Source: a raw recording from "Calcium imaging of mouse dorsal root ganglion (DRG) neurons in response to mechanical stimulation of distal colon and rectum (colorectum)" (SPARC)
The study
The authors keep DRGs connected to the colorectum ex vivo, stimulate the colorectum by distension, mucosal shear and chemicals, and ask which sensory neurons respond and where they lie. VGLUT2 sensory neurons express GCaMP6f (brighter when calcium rises).

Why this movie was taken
It is one recording of many, made to collect responses ganglion by ganglion; it was not chosen for what it shows and may be uneventful. T13 ganglion, male mouse 20200623, 17.2 weeks, saline group. The stimulus, read from the file name, is fluid flow along the colorectal lining; onset times are not recorded. 'Lyr1' is not explained. Only a small share of a ganglion's neurons serve the colon. Top: widefield fluorescence, reduced in size. Bottom: same field, aligned, each spot's rise over its baseline relative to its surroundings (black none, white 4%), lightly smoothed; it hides field-wide changes, and focus shifts, movement or debris can light it up; rings or crescents are probably dust. 175 frames, one in 12 of 2100, over about 35 s (timed from this mouse's other recordings), so brief events can be missed. Scale unknown.

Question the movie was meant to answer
Do any neurons in this ganglion change their calcium signal during mucosal shear, and if so which, when and for how long?

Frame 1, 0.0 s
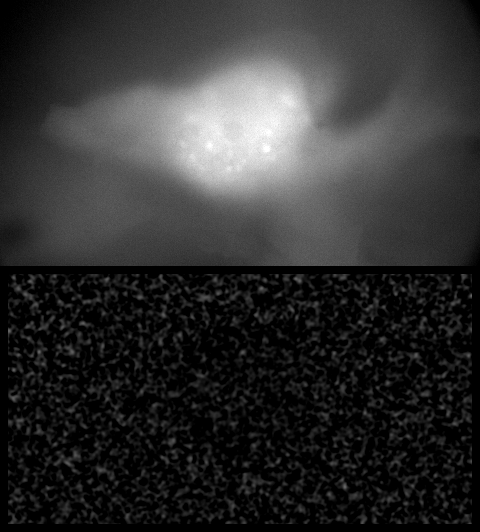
This T13 ganglion holds the cell bodies of sensory neurons, each with a single axon that splits, one branch running to the periphery and the other to the spinal cord. It forms the bright swelling, continuous with paler tapering tissue on both sides that is probably nerve and root. Most VGLUT2 neurons here should serve skin, muscle or other viscera, and only a few the colorectum. In work on other preparations, fluid shear across the mucosa opens mechanically gated channels in colonic endings, directly or through signals from epithelial cells. The resulting spikes travel to the ganglion and invade the soma, where voltage-gated channels admit calcium and GCaMP6f brightens within a fraction of a second, then fades as calcium is cleared. The experiment asks which somata, if any, are driven this way.

At this moment no neuron stands out as active: the map of rise over baseline shows only fine-grained noise, no weaker outside the ganglion than within it. A few compact somata already shine in the lower and right parts of the ganglion, but steady brightness can reflect high GCaMP6f expression, shallow position or raised resting calcium. Darker rounded patches are perhaps neurons with little reporter. Scattered light from deeper cells makes the haze, so weak responses could be missed.

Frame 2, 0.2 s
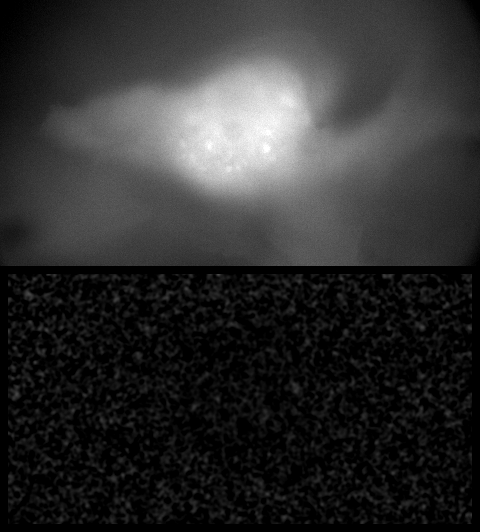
The ganglion's neurons stay quiet over this first fifth of a second: no soma gains calcium that can be told from noise. The same bright somata hold their places with no local rise over baseline, so their brightness still looks like a standing property, such as reporter level, depth or resting calcium, rather than a response beginning now. The faint speckle in the map weakens across the whole field, beyond the ganglion as well as within it, so it does not report neurons falling silent together; the very first map probably averages fewer neighbouring moments.

GCaMP6f usually begins to brighten within tens of milliseconds of a spike burst, so a strong discharge reaching an in-focus soma early in this interval would probably have started to show. One or two spikes, or firing in a deep cell, could still be hidden. Since the flow's onset is unknown, this quiet may simply precede the shear and does not show that these neurons are insensitive to it.

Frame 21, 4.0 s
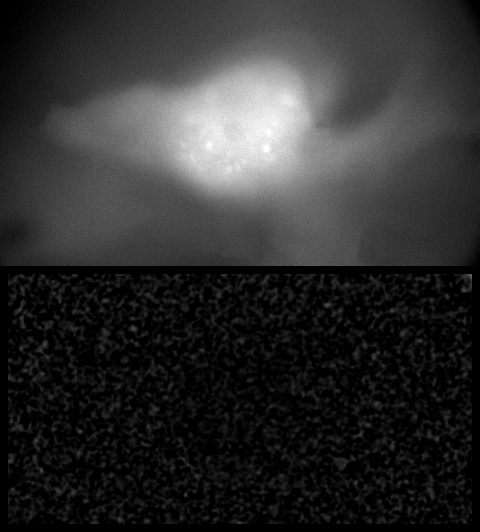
The ganglion's neurons remain quiet through these nearly four seconds: no soma shows a calcium rise that stays in place from one moment to the next. The compact bright somata in the lower and right parts of the ganglion keep their places and their sharpness, so neither calcium entry nor a focus change is altering them. That steadiness strengthens the view that their brightness reflects reporter level, depth or stable resting calcium.

The random speckle is faintest over the ganglion, where the light is strongest, so a modest rise in a shallow soma should be easier to detect there than in the surrounding tissue. In lumbosacral DRG, GCaMP6f resolves single spikes up to about 4 Hz, and at 8 Hz the signal stays raised (PMC6513768). Sustained firing in an in-focus neuron is therefore unlikely here, though isolated spikes or deep cells could be missed. Either the flow has not begun, or it is not yet strongly driving any visible neuron.

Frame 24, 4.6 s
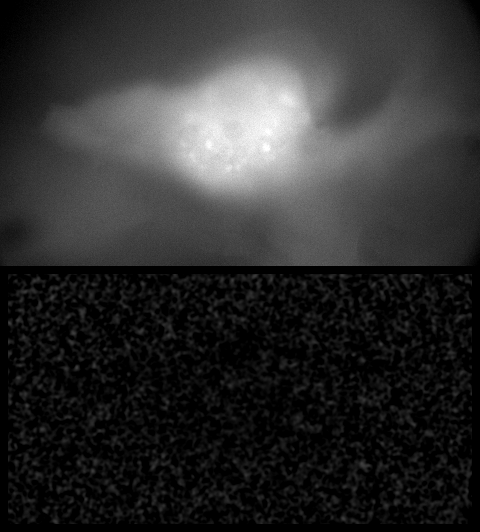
The ganglion and its nerve shift together within a fifth of a second, between 4.4 and 4.6 s, by roughly a tenth of a small soma's width or less, while the neurons stay at resting calcium. The field's edges do not move with them, so the tissue itself has been displaced, and the right side of the ganglion moves a little further than the left. A pull through the attached nerve, from gut movement or the start of flow, could do this, but nothing here reports the cause.

No soma brightens step by step as GCaMP6f would during a spike burst. A slightly denser patch of speckle at the ganglion's edge appears at the same moment as the shift and is no stronger than patches outside the ganglion, so movement or noise explains it better than calcium entry. The somata keep their sharpness, so the shift is mainly sideways. The quiet fits either shear that has not begun or a visible population that mostly serves targets other than the colorectum.

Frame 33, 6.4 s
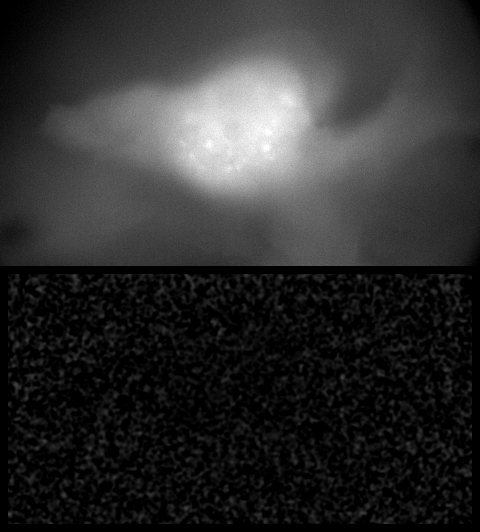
The ganglion's neurons remain at rest through these 1.8 seconds: no soma builds a calcium rise that holds its place. The tissue stays where it settled after the small displacement at 4.6 s, so whatever moved it has not yet let go. The denser speckle at the ganglion's edge fades within about half a second; a strong burst would probably have left a compact, cell-sized glow, so this patch fits the displacement or noise better than firing.

Between about 5.2 and 5.8 s the whole view dims by roughly 0.4%, background as well as ganglion, so this is probably illumination and not a shared fall in calcium. So far no visible neuron shows sustained drive from the gut. Because the map removes changes shared across the field, and the flow's onset is unknown, this cannot separate a colorectum not yet sheared from a visible population that does not respond to shear.

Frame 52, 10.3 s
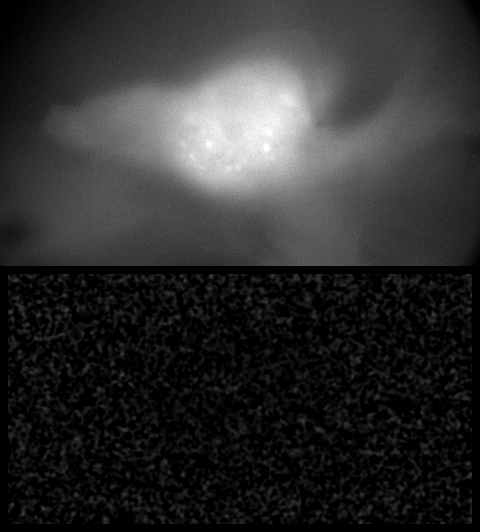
The ganglion's neurons stay at resting calcium through these 3.9 seconds: no soma rises above its surroundings and holds that rise, and the speckle over the ganglion reshuffles from moment to moment as noise does. The small somata keep their sharpness, and the tissue stays close to the position it took up at 4.6 s. If a pull on the nerve caused that displacement, it has lasted several seconds without exciting any visible cell.

About ten seconds without a visible response makes sustained shear-evoked firing in any shallow, in-focus neuron unlikely so far. In other work, colorectal mucosal afferents are generally silent at rest and answer light stroking with only a brief burst (PMC6288476), so a few spikes in such a cell could still have been missed. The flow may also not have started.

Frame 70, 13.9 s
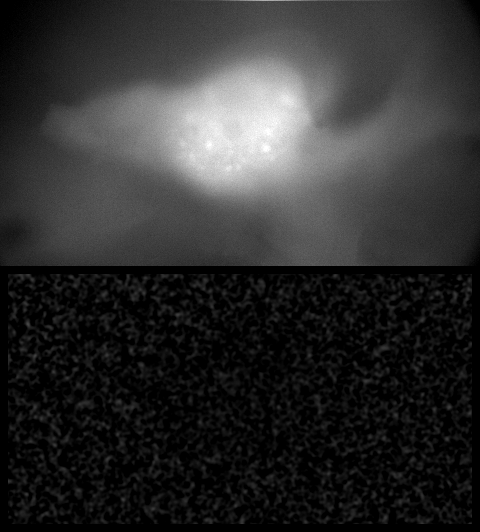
The ganglion's neurons stay at resting calcium through these 3.6 seconds. No soma gains GCaMP6f signal above its surroundings and keeps it, and the compact bright cells in the lower and right parts hold their places and sharpness apart from a very slight creep back from the earlier displacement. A faint spot over the paler nerve or root tissue at 11.5 s is gone about half a second later. It lies away from the visible cell bodies and barely exceeds the noise, so I do not count it as axonal or somatic activity.

The visible neurons therefore show no sustained drive from the colorectum so far. Either the shear has not begun, or they probably serve other targets or respond too weakly to spike repeatedly. Brief firing between sampled moments, or in deeper cells, remains possible.

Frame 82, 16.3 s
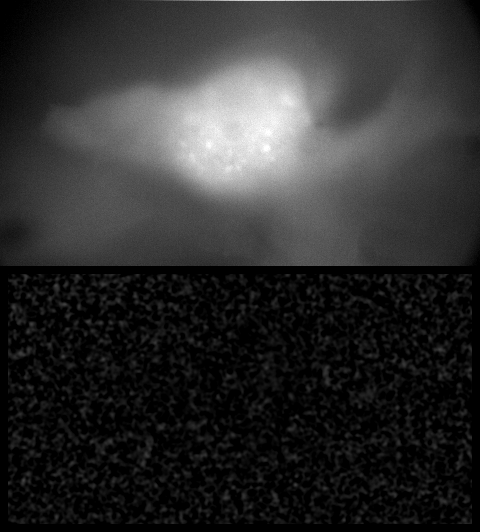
The ganglion's neurons stay at resting calcium through these 2.4 seconds. No soma shows a GCaMP6f rise that builds or persists, and the compact bright cells keep their places and relative brightness. Two slightly denser patches of speckle appear only at the end, one below the nerve or root and one just beyond the ganglion's edge. They lie off the visible somata and are no stronger than the flicker elsewhere, so I read them as noise.

I earlier allowed for firing missed between sampled moments, but that now seems a smaller concern for strong bursts, because somatic calcium usually clears more slowly than the gap between samples. What could still escape is one or two spikes, or firing in cells too deep or blurred to resolve. Nearly halfway through the recording, either the shear has not begun or it is not strongly driving any visible neuron, as expected if few of them serve the colorectum.

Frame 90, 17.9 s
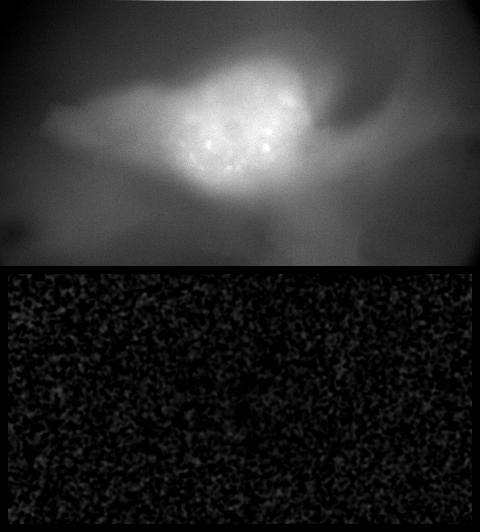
The ganglion's neurons stay at resting calcium through these 1.6 seconds: no soma gains GCaMP6f signal over its surroundings. The two denser patches of speckle seen at 16.3 s fade into the background within about half a second, which supports reading them as noise. The somata and darker rounded profiles keep both position and sharpness, so these are good conditions for a calcium rise to show.

Just past the middle of the recording, no visible neuron has shown a sustained discharge. If the shear is already under way, the shear-sensitive afferents in this ganglion are probably few, deep, or firing too sparsely to raise somatic calcium detectably. Few would be unsurprising: mucosal afferents make up about 4% of mechanosensitive fibres in the mouse splanchnic pathway, whose cell bodies lie in thoracolumbar ganglia, against about 25% in the pelvic pathway (PMC6288476). If flow has not begun, this quiet is only their resting state, and the movie cannot yet separate the two.

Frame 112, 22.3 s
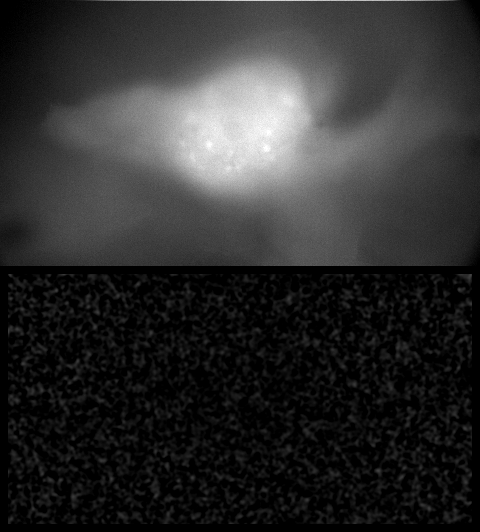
The ganglion's neurons stay at resting calcium through these 4.4 seconds, with no soma gaining GCaMP6f signal over its surroundings from one moment to the next. The compact bright somata in the lower and right parts keep their places. The small cluster at the lower edge is at most slightly softer by the end, with no calcium signal of its own. A drop of about 0.6% near 19.5 s affects the background as much as the ganglion, so it is probably illumination and not neurons losing calcium together.

The visible cells have also shown no clear spontaneous transients in over 22 seconds. In vivo, about a tenth of DRG neurons in control mice were scored as spontaneously active (PMC11017743), so most should be silent, and this quiet fits an animal from the saline group, presumably the controls. It also means that spontaneous activity would be unlikely to mask a strong shear response in a shallow cell. Without the flow's onset, the movie still cannot tell unstimulated endings from insensitive ones.

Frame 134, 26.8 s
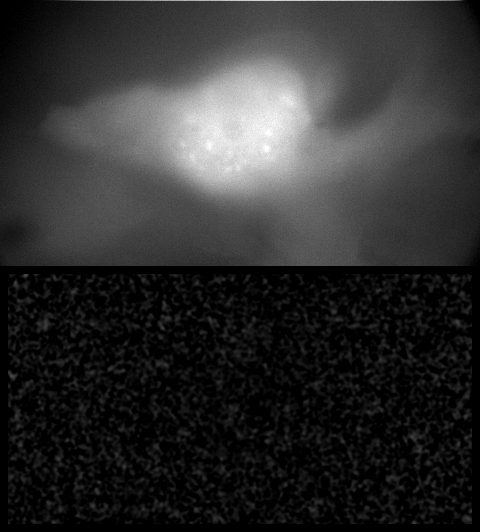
The ganglion's neurons stay at resting calcium through these 4.5 seconds, and no soma builds or holds a GCaMP6f rise over its surroundings. The tissue lies still for most of this time and then, just at the end, begins to slide back opposite to its displacement at 4.6 s. The small somata keep about the same sharpness, and no cell appears to have taken up calcium as the movement starts.

This quiet still leaves room for weak responses. Light from deeper neurons and neuropil adds to each soma's signal, so a real rise inside one cell is diluted, and a few spikes could stay within the flicker. A sustained discharge in a shallow soma should still have stood out. With about three quarters of the recording past, no visible neuron appears strongly driven, whether because the shear has not reached its endings or because it serves another target.

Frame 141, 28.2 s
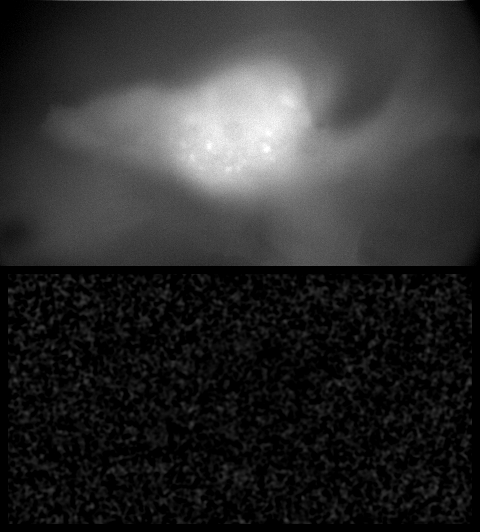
The ganglion and nerve keep sliding back through these 1.4 seconds, opposite to their displacement at 4.6 s, while no soma gains a GCaMP6f rise that outlines a cell. A faint, diffuse patch forms near the small somata where the ganglion meets the paler nerve or root, from about 27.4 s, and is still there at 28.2 s. Its local gain is only about 0.9%, and it grows in step with the slide.

The same spot lost about 0.5% when the tissue jumped the other way at 4.6 s. A signal that falls with one displacement and rises with the reverse is better explained by bright and dark structures moving under a fixed view than by spikes admitting calcium, so I do not count it as a response. What pulls the tissue cannot be seen; gut movement or flow acting through the nerve are guesses. About seven seconds remain, and no visible neuron is convincingly driven.

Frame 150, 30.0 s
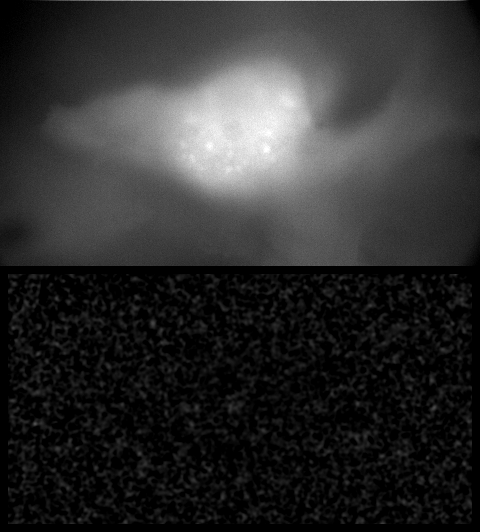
The ganglion's neurons stay close to resting calcium through these 1.8 seconds, with no soma building a GCaMP6f rise from one moment to the next. The backward slide slows and is nearly complete by 30.0 s. The faint patch near the small somata toward the nerve or root holds a local gain of well under 1% throughout, without sharpening into a cell, as a shifted structure would. A neuron firing in bursts would be more likely to rise and fall.

A second faint, diffuse patch is clearest at 30.0 s near the dark rounded profile in the ganglion's middle. It is barely above the flicker and outlines no cell. A profile that is dark against bright surroundings will show a false gain along one side when it moves, so this too probably reflects displacement. With about five seconds left, no visible neuron shows a convincing shear response.

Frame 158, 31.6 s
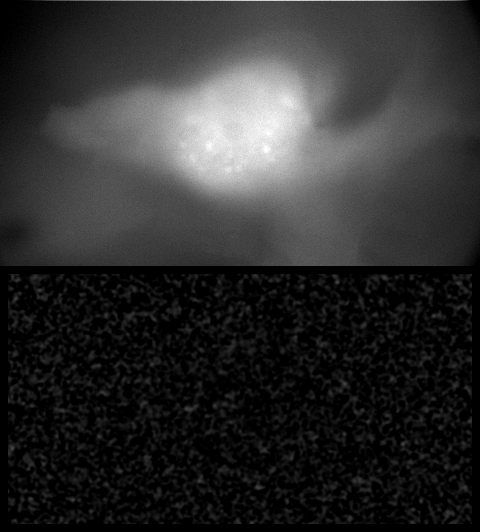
The ganglion's neurons stay close to resting calcium through these 1.6 seconds, and the tissue now lies still in its new position. The patch near the dark rounded profile weakens from its clearest moment at 30.0 s to a faint residue without sharpening into a cell, so it does not become a sustained soma signal. A small spot at 30.8 and 31.0 s lies off the ganglion, beyond the tapering nerve or root, so it cannot come from a visible soma.

The faint patch beside the small somata toward the nerve or root remains, and the streak seen there at 31.4 and 31.6 s is its brightest part standing out of the flicker. Its local gain is still only about 0.9% and has lasted since the tissue slid, so displacement remains the likelier cause, although weak tonic calcium in a blurred cell cannot be excluded. I leave it uncounted. With about three seconds left, no visible neuron shows a convincing shear response.

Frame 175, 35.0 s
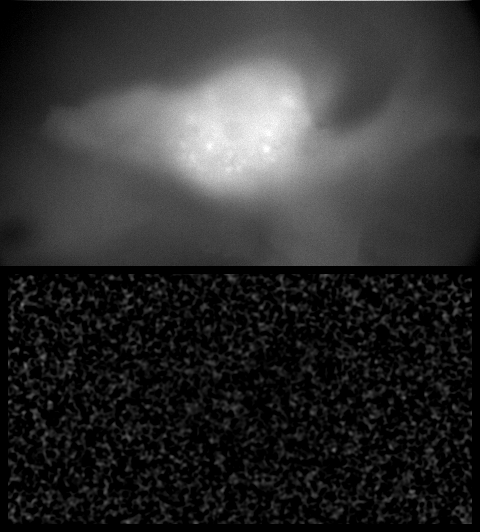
The ganglion's neurons end the recording near resting calcium, with no soma showing a GCaMP6f rise that builds and outlines a cell. The faint patch beside the small somata toward the nerve or root dips briefly near 33.6 s but otherwise stays to the end, as the tissue stays displaced. Diffuse haze in the lower ganglion at 35.0 s outlines no cell and comes as speckle strengthens across the whole field, least over the ganglion, so it is not neuronal; the last map, like the first, probably averages fewer neighbouring moments. The finest detail in the ganglion is about 2% weaker than at mid-recording, which fits a slight loss of focus.

Across 35 s, no visible neuron shows a convincing shear response. A brief local rise of about 5% in an in-focus soma would have stood out, whereas one of 1 to 2% would usually have been lost. This argues against strong drive of shallow cells if flow was delivered, but cannot exclude sparse spikes, deep afferents or shear that never reached the endings.

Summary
Each sensory neuron in this T13 ganglion has a soma connected by its axon to a peripheral target and to the spinal cord. In other work, flow along the colorectal lining excites some afferents, whose somata then brighten with GCaMP6f as spikes admit calcium (PMC6513768).

Here that sequence never became visible. From 0.0 to 35.0 s the ganglion's neurons stayed near resting calcium, and the compact bright somata showed no lasting local rise. The clearest event was mechanical. The ganglion and nerve jumped by roughly a tenth of a small soma's width or less between 4.4 and 4.6 s, held nearly still, then slid back past their starting position between about 26.6 and 30 s. Faint patches near somata toward the nerve or root and beside a dark rounded profile appeared with the slide. The first of these stayed to the end at a local gain below 1%. Small dimmings near 5.5 and 19.5 s were shared with the background and are probably illumination. The stronger speckle at 0.0 and 35.0 s spans the whole field and is probably a processing effect.

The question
No visible neuron shows a convincing calcium change, so I can name no responder, onset or duration. No rise over the ganglion exceeds the equally large random falls. The lasting patch from about 27.4 s began with tissue movement, and the same spot dimmed when the tissue moved the other way at 4.6 s, so I do not count it.

The movie answers the question only partly. A brief rise of about 5% in an in-focus soma would have been found, one of about 3% only sometimes, and one of 1 to 2% would usually have been missed. In another mouse's L1 ganglion, distension raised single somata by up to about 13% on the same measure. In this ganglion, a distension recording of the same layer also showed no clear responder, so the visible cells may include few or no colorectal afferents. The movie cannot show that they are insensitive to shear, because the flow's onset is unknown. Sparse spikes, deep or blurred afferents, and changes shared across the field could also be missed.

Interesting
1. Silence is plausible for a thoracolumbar ganglion. Mucosal afferents are about 4% of mechanosensitive fibres in the mouse splanchnic pathway but about 25% in the pelvic pathway, and they answer stroking with brief bursts (PMC6288476). Filming an L6 ganglion in the same animal, with a logged flow onset, would test whether the shear was effective.

2. The tissue moved abruptly once and slid back later (confident). A pull on the attached nerve from flow, colorectal contraction or the bath might cause it (a guess). Filming the gut alongside the ganglion, stopping the flow, or relaxing the smooth muscle would separate these. If flow was responsible, the movements could mark its start and end, but nothing here shows that.

3. Small somata shine steadily, while a rounded profile about twice their width stays dark. They may differ in reporter level, resting calcium or depth, and the dark profile may be a larger neuron with little reporter. I am confident of the contrast but not its cause. A second recording of this ganglion, labelled Lyr2, brings different somata into focus, so 'Lyr' probably means focal layer, and cells in other layers would be missed here. Focal stacks, staining for GCaMP, VGLUT2 and size-class markers, and a depolarising high-potassium challenge would show which cells can report calcium.

